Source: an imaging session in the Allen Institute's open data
# Strong gratings turn down most visible inhibitory cells in upper visual cortex

One might expect inhibition in the cortex to grow with the strength of a stimulus. In this patch of mouse primary visual cortex, most of the visible inhibitory neurons did the opposite. They were busy while the animal ran in front of an empty grey screen, and a high-contrast grating lowered the activity of 85% of them. Only 9% were excited.

Within that minority, fourteen scattered cells behaved as a unit. They burst together even with nothing on the screen, and when they did, about a quarter of the other cells dipped. They could be part of the circuit behind the suppression, but hardly all of it. Fast gratings did little to recruit the fourteen and suppressed the majority just as well. The inhibitory network here seems to have more than one way of being turned down.

## The circuit and the experiment

Cortical inhibitory neurons fall into a few families. Parvalbumin (PV) cells inhibit the cell bodies of excitatory neurons. Somatostatin (SST) cells inhibit dendrites and many other interneurons. VIP cells mainly inhibit SST cells, and so can release excitatory neurons from inhibition. Lamp5 cells, including neurogliaform cells, are common in layer 1, and Sncg cells form a smaller fifth family. Because these families inhibit one another, a stimulus can change which kind of inhibition dominates.

The mouse was a male of six and a half months, bred to make the calcium indicator jGCaMP8s in inhibitory neurons of all families. Eight planes, each 400 µm wide and lying 29 to 300 µm deep, were imaged about 11 times a second for an hour. They span layer 1 and layer 2/3. Setting aside faint cells and cells seen in two planes leaves 402 neurons. Their families are unknown, so every family name given to them below is a guess.

The mouse belongs to a study of learning, but in this session it only watched, free to run on a disc. It saw 1,091 drifting gratings in eight directions, each for two seconds with a second of grey between. Two blocks varied contrast from 5% to 80% at a drift rate of one cycle per second (1 Hz). Two others varied drift rate from 1 to 15 Hz at 80% contrast. Six minutes of grey divided the session in half. The logged grating times ran 20 seconds early and were corrected against the cells' responses. Each grating's contrast, rate and direction were inferred from a numbered code, with the compass directions least certain. The mouse was a keen runner, moving about four-fifths of the time and taking long rests only near the end.

Activity is given as ΔF/F, the percentage by which a cell's fluorescence exceeds its baseline. A response is the change from just before a grating to its final second, in points on that scale.

## Contrast lowers the activity of most cells

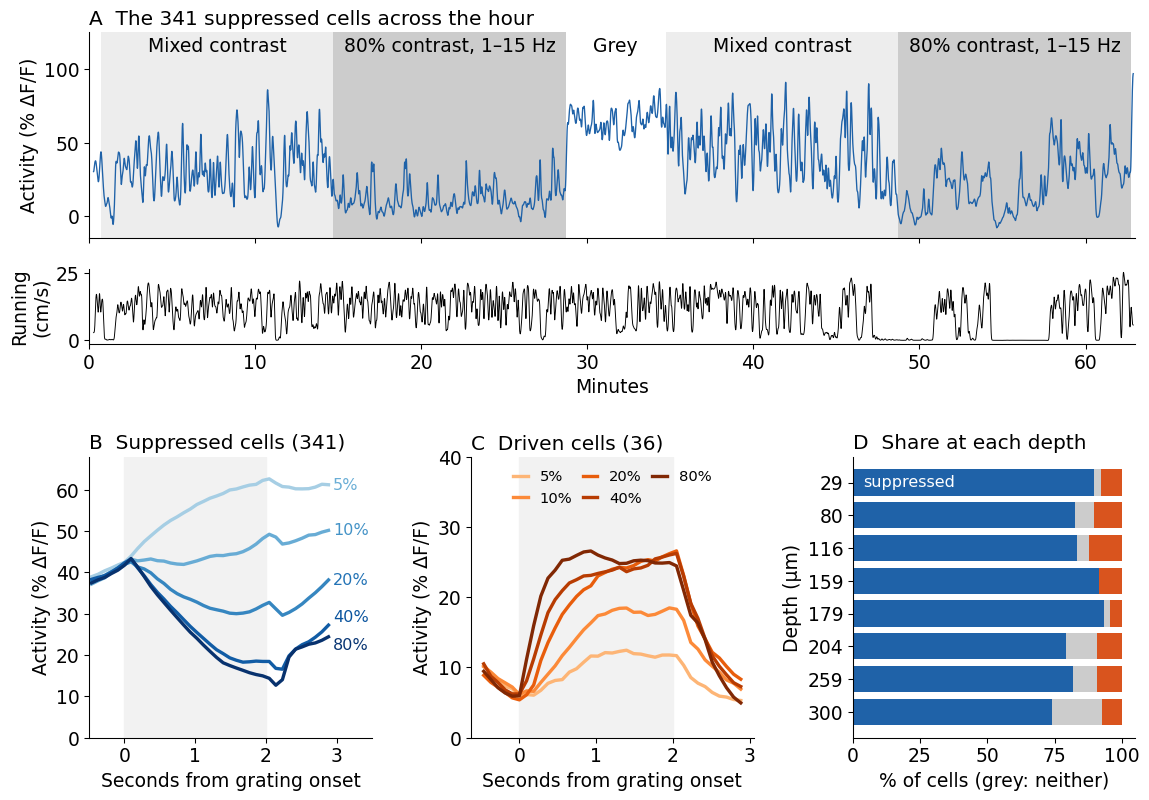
Gratings of 40–80% contrast suppressed 341 of the 402 cells and drove 36. The suppressed cells averaged 65% ΔF/F during the long grey period. During gratings of 5, 10, 20, 40 and 80% contrast they averaged 60, 45, 31, 20 and 18%. The typical cell was halfway through this decline at only 13% contrast. Driven cells mirrored them, nearly quiet on grey and at full response by 20% contrast.

The changeover began quickly. Driven cells started to rise within about 0.1 seconds of a strong grating, and suppressed cells had turned downward by about 0.2 seconds. When the gratings ended at mid-session, the suppressed cells recovered with a time constant of about 2.4 seconds, part of which is the slowness of calcium signals. They then stayed high for the whole six minutes.

Their climb during 5% gratings is therefore partly recovery from the previous stimulus. Some of it is real excitation, since they rose 9 ± 3 points more than on the few trials when the grating was left out.

Suppressed cells made up 74–93% of every plane, but shallow ones gave way sooner. The halfway contrast was 11–13% in the top three planes and 16% at 259 µm, and the gradient appeared in both halves of the session.

Running does not explain the suppression. The mouse ran at 10–12 cm/s at every contrast, and the effect remained when it stood still. Nor does the glow of surrounding axons and dendrites, which also dimmed: 329 cells were still suppressed with that glow wholly subtracted. In the separate drift-rate blocks, 337 of the 341 fell again.

Other work offers a partial explanation. VIP cells respond to faint gratings and are suppressed by strong ones, while SST cells prefer strong ones (Millman and colleagues, eLife, 2020). Sncg cells are also suppressed by gratings. But a survey of molecularly identified interneurons found the other four families mostly excited (Bugeon and colleagues, Nature, 2022). Its gratings lasted only half a second, and over that span only about one cell in ten here was clearly below its earlier level. Even so, a share of 85% is too large to assign comfortably to VIP and Sncg cells.

Sampling probably contributes, because constantly active cells are bright and easy to find. Of the brightest quarter of cells, 97% were suppressed, against 72% of the dimmest quarter. The rest may reflect the circuit. If a sustained grating lowers the firing of local excitatory neurons, the interneurons they feed should fall with them. Excitatory cells were not recorded, so this remains a guess.

## Fourteen cells burst together, and others dip

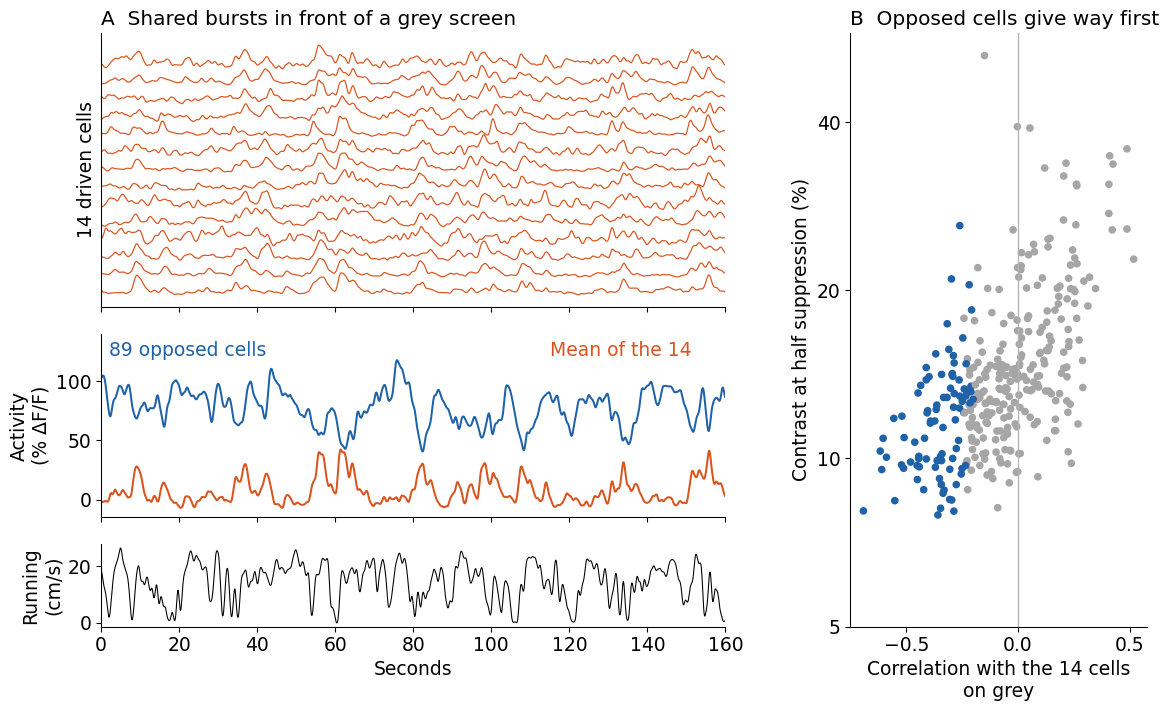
During the grey period, spontaneous activity sorted the cells into several tightly knit groups. Most were made of suppressed cells, but one stood apart. Its 14 members had an average pairwise correlation of 0.50 after allowing for running, and all 14 proved to be grating-driven cells. They were not neighbours sharing stray light: they lay in seven planes, on average about 190 µm apart sideways. Twelve were at 179 µm or shallower.

The group produced 36 bursts in just under six minutes. A typical burst lasted 2.4 seconds and reached about 19 points, as large as the group's average response to a strong grating. Bursts came irregularly, with a median gap of nine seconds, and were almost unrelated to running speed.

As the group rose, 89 of the suppressed cells reliably fell, with an average correlation of −0.36 (−0.16 before correction for background glow). Chance would have produced fewer than one such cell. These opposed cells were commonest at 80 µm, where they made up about half of the suppressed cells. The opposition carried over to the contrast blocks: when the 14 responded more than usual to a given grating, the 89 were lower than usual (average correlation −0.20).

This spontaneous relationship also predicted how a cell treated contrast. The more a suppressed cell opposed the group on grey, the less contrast it took to suppress it (rank correlation 0.57, or about 0.4 among cells at the same depth). Opposed cells were half suppressed at 12% contrast. Another 39 suppressed cells rose along with the bursts, and they held out until 20%.

The suppressed majority is thus a mixture, and a burst did not reproduce the effect of a grating. Opposed cells dipped by about 15 points, but the majority as a whole dipped by only 3, against 20 for a strong grating.

One plausible reading is that most of the 14 are SST cells, pooling input from the same excitatory population and inhibiting shallow VIP and layer 1 cells. One member, however, lay in layer 1, where SST cell bodies are rare. Mutual inhibition between SST and VIP cells would produce such a seesaw. The recording cannot tell which side moves first, or exclude a shared input such as an arousal signal that pushes the two sides apart.

## Fast gratings suppress with little help from the fourteen

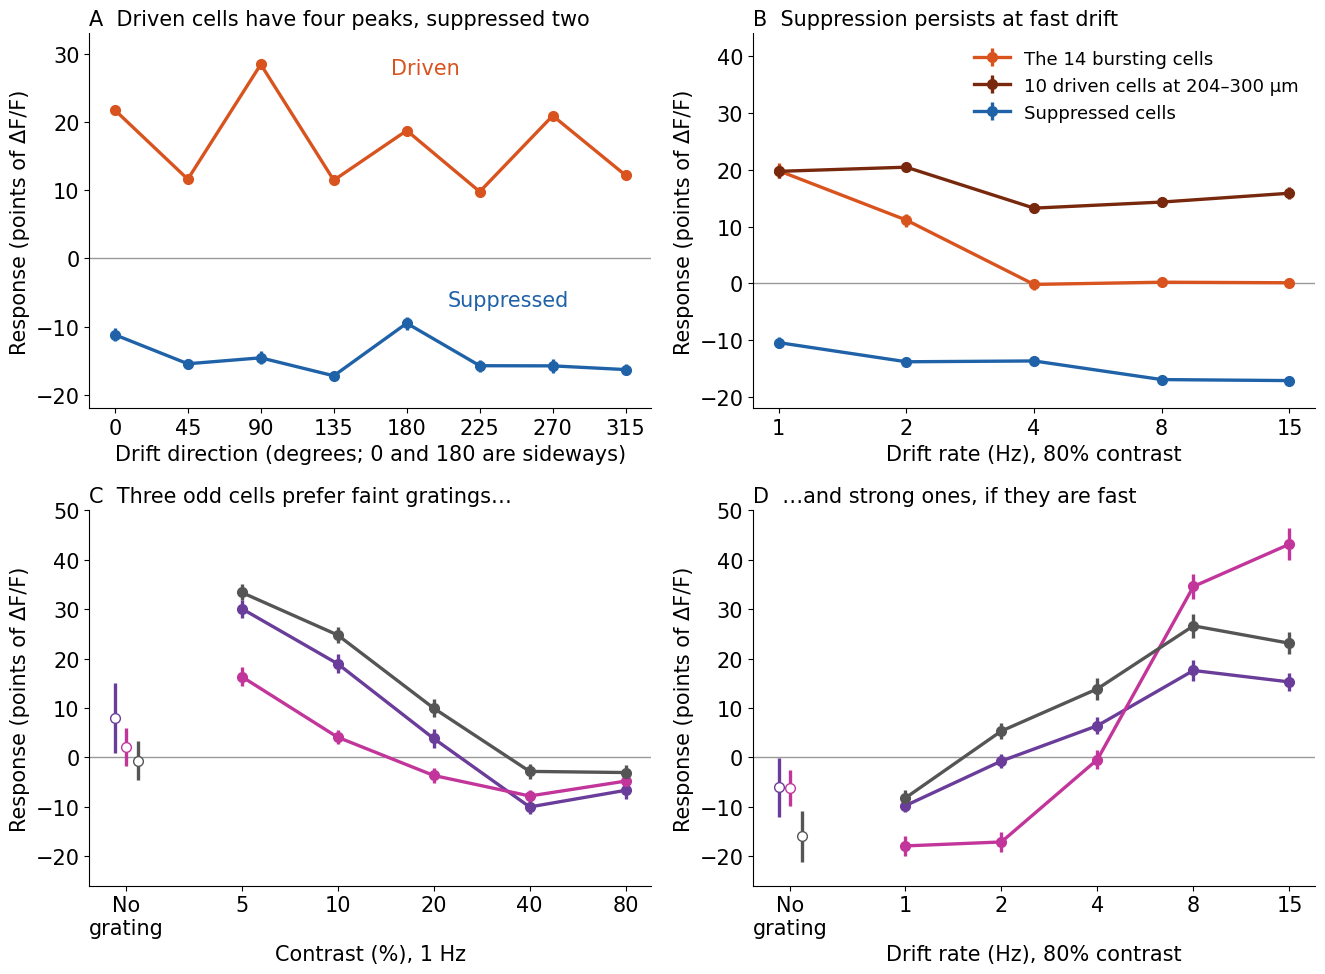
If the fourteen were the only source of suppression, a stimulus that failed to recruit them should spare the majority. Drift rate supplies that test, and the prediction fails (panel B). The group's average response fell from 20 points at 1 Hz to 11 at 2 Hz, and to zero at 4 Hz and above. At the fastest rates a few members still climbed late in the grating, while a few others fell. The suppressed cells dropped by 11 points at 1 Hz and by 18 at 15 Hz. Even the 89 opposed cells were strongly suppressed at 15 Hz, by 22 points.

Some deeper cells kept responding strongly. Of the 36 driven cells, 24 had a rise that was clear even before any correction for background glow. Those at 179 µm or shallower fell from 23 points at 1 Hz to about zero at 15 Hz. The ten deeper ones went only from 20 to 16. The numbers are small and the boundary was chosen after seeing the data, so this division by depth is tentative.

Suppression also changed with depth. At 259–300 µm, suppressed cells fell three times as far for the fastest gratings as for the slowest, by 20 points against 6. Shallow cells were already near their floor at 1 Hz.

Slow and fast motion therefore produce a similar quiet in the majority with different inhibitory cells left active. The deeper driven cells, perhaps PV cells fed by fast input from layer 4, could supply the inhibition at high rates. Alternatively, fast gratings may withdraw excitation that the majority needs to stay active.

## Driven cells favour horizontal and vertical, the majority sideways drift

The driven cells responded twice as strongly to horizontal and vertical gratings as to oblique ones, 22 points against 11 (panel A above). Twenty-eight of the 36 preferred one of these two cardinal orientations, and 19 preferred horizontal bars drifting up or down.

Many favoured both. Cells that preferred a cardinal orientation in the first half of the session gave it 26 points in the second half. They gave 16 points to the orientation at right angles, and only 8 to the obliques in between. An ordinary orientation-tuned neuron responds least at right angles to its favourite. Mouse visual cortex is known to over-represent cardinal orientations, and interneurons that pool many excitatory neighbours could inherit both peaks from that bias.

The suppressed cells favoured a single axis. From the same starting level, they fell by 10 points for sideways drift, by 15 for upward or downward drift and by 16 for obliques. A pure seesaw would make upward and downward drift the best suppressors, since they drove the fourteen three times as hard as obliques did. They suppressed the majority no better.

The sideways preference appeared in both halves of the session and was largest for weak gratings. At contrasts of 5–20%, suppressed cells were about 10 points more active for sideways drift than for other directions. Millman and colleagues found that VIP cells favour faint front-to-back motion, the kind a running mouse sees. In this mixed population, the two sideways directions did not differ reliably.

## Three cells like gratings faint or fast

Three cells, within about 70 µm of one another at depths of 179 and 204 µm, were excited by two very different stimuli (panels C and D above). Slow gratings at 5% contrast raised them by 17–34 points. At 15 Hz, gratings of 80% contrast raised them by 16–44 points. The pattern repeated in both halves of the session. Unlike the majority, all three were fairly quiet on grey.

Slow gratings at 80% contrast brought no such rise. The cells fell by 8–18 points in the drift-rate blocks, but much of that was the previous response fading. They fell by 6–16 points when the grating was left out, and slow, strong gratings left them near or above their level on grey.

Faint and fast gratings have one thing in common here: neither does much to recruit the fourteen-cell group. These three may receive excitation from gratings of every kind, which shows only when that group's inhibition is absent. That is only a guess, and they did not dip during the group's spontaneous bursts.

## Running acts within seconds, and rest acts slowly

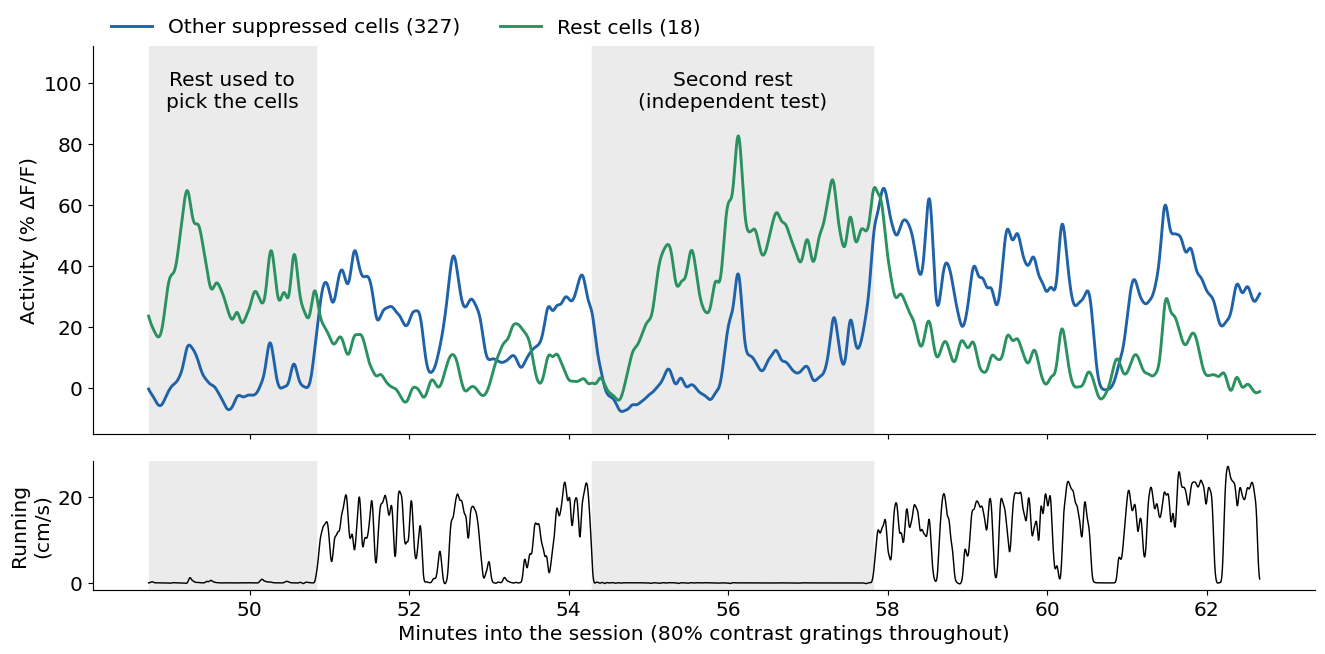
In the last block the mouse alternated between running and standing, with 132 trials of each. Running raised the activity of 311 cells and lowered that of 12. Suppressed cells averaged 33% ΔF/F during running and 7% during stillness. The driven cells' response to slow gratings roughly tripled. So running lifted both camps, in keeping with evidence that it does more than switch SST cells off through VIP cells (Dipoppa and colleagues, Neuron, 2018).

A small set of cells followed a slower clock. Eighteen were clearly more active during one long rest than in the running that followed. In a second rest, lasting three and a half minutes, 17 of them did the same, compared with 14% of other cells. All 18 lay at 179 µm or shallower, and 14 were suppressed by gratings. They did not need rest to be active, since they were also busy while the mouse ran through the contrast blocks.

Stopping did not itself switch them on. In the second rest they averaged 1% ΔF/F for the first half minute, reached half their eventual level after about 45 seconds, and then averaged 48%. When running resumed they took nearly half a minute to fall halfway back. In this block their activity followed the last 20–40 seconds of behaviour better than the present moment. A slowly changing neuromodulator would fit, and some VIP and Lamp5 subtypes are known to favour rest (Bugeon and colleagues). The delay comes from this one rest, with no pupil measurement, so it is a rough estimate.

Speed alone did not fix the majority's activity either. With the same set of gratings and nearly the same speed, 15–16 cm/s, suppressed cells averaged 11% ΔF/F during the sustained running of the first drift-rate block and 33% during the running bouts of the last. Running after a rest may bring more arousal. But the cells had already gained about 15 points between the two contrast blocks, before any long rest, so a slow change in the animal or in the fluorescence baseline could explain much of the gap.

## Almost no cell is indifferent

All but one of the 402 cells responded differently to different gratings, beyond what shuffled timing would give. The background glow did so too, but 94% of cells still passed with everything they shared with it removed. They include nearly all of the 25 that strong, slow gratings neither drove nor suppressed; many of these rose for faint gratings or fell for fast ones. A search for excitation by strong gratings alone would have dismissed nine cells in ten. Truly silent cells may have gone undetected, or lie among the 75 cell bodies too faint to judge, three-quarters of them in the two deepest planes.

The nearest thing to a loner was a layer 1 cell at 29 µm. It stayed below 17% ΔF/F all hour except once, when it climbed to about 100% for 21 seconds while its surroundings changed little. The episode spanned about seven gratings. It could be the self-sustained firing that some neurogliaform cells show in brain slices, or a calcium event unrelated to spikes.

## What this suggests about the circuit

In this one running mouse, an empty screen was a state of widespread inhibitory activity. Contrast shifted that activity from many cells to a few, and drift rate determined which few. This does not mean that excitatory neurons received less inhibition, since a handful of cells can have powerful outputs and many of the suppressed cells may chiefly inhibit other interneurons. Molecular identification of these same cells would test the two main guesses: that the fourteen are mostly SST cells, and that the suppressed majority reaches well beyond the VIP family.

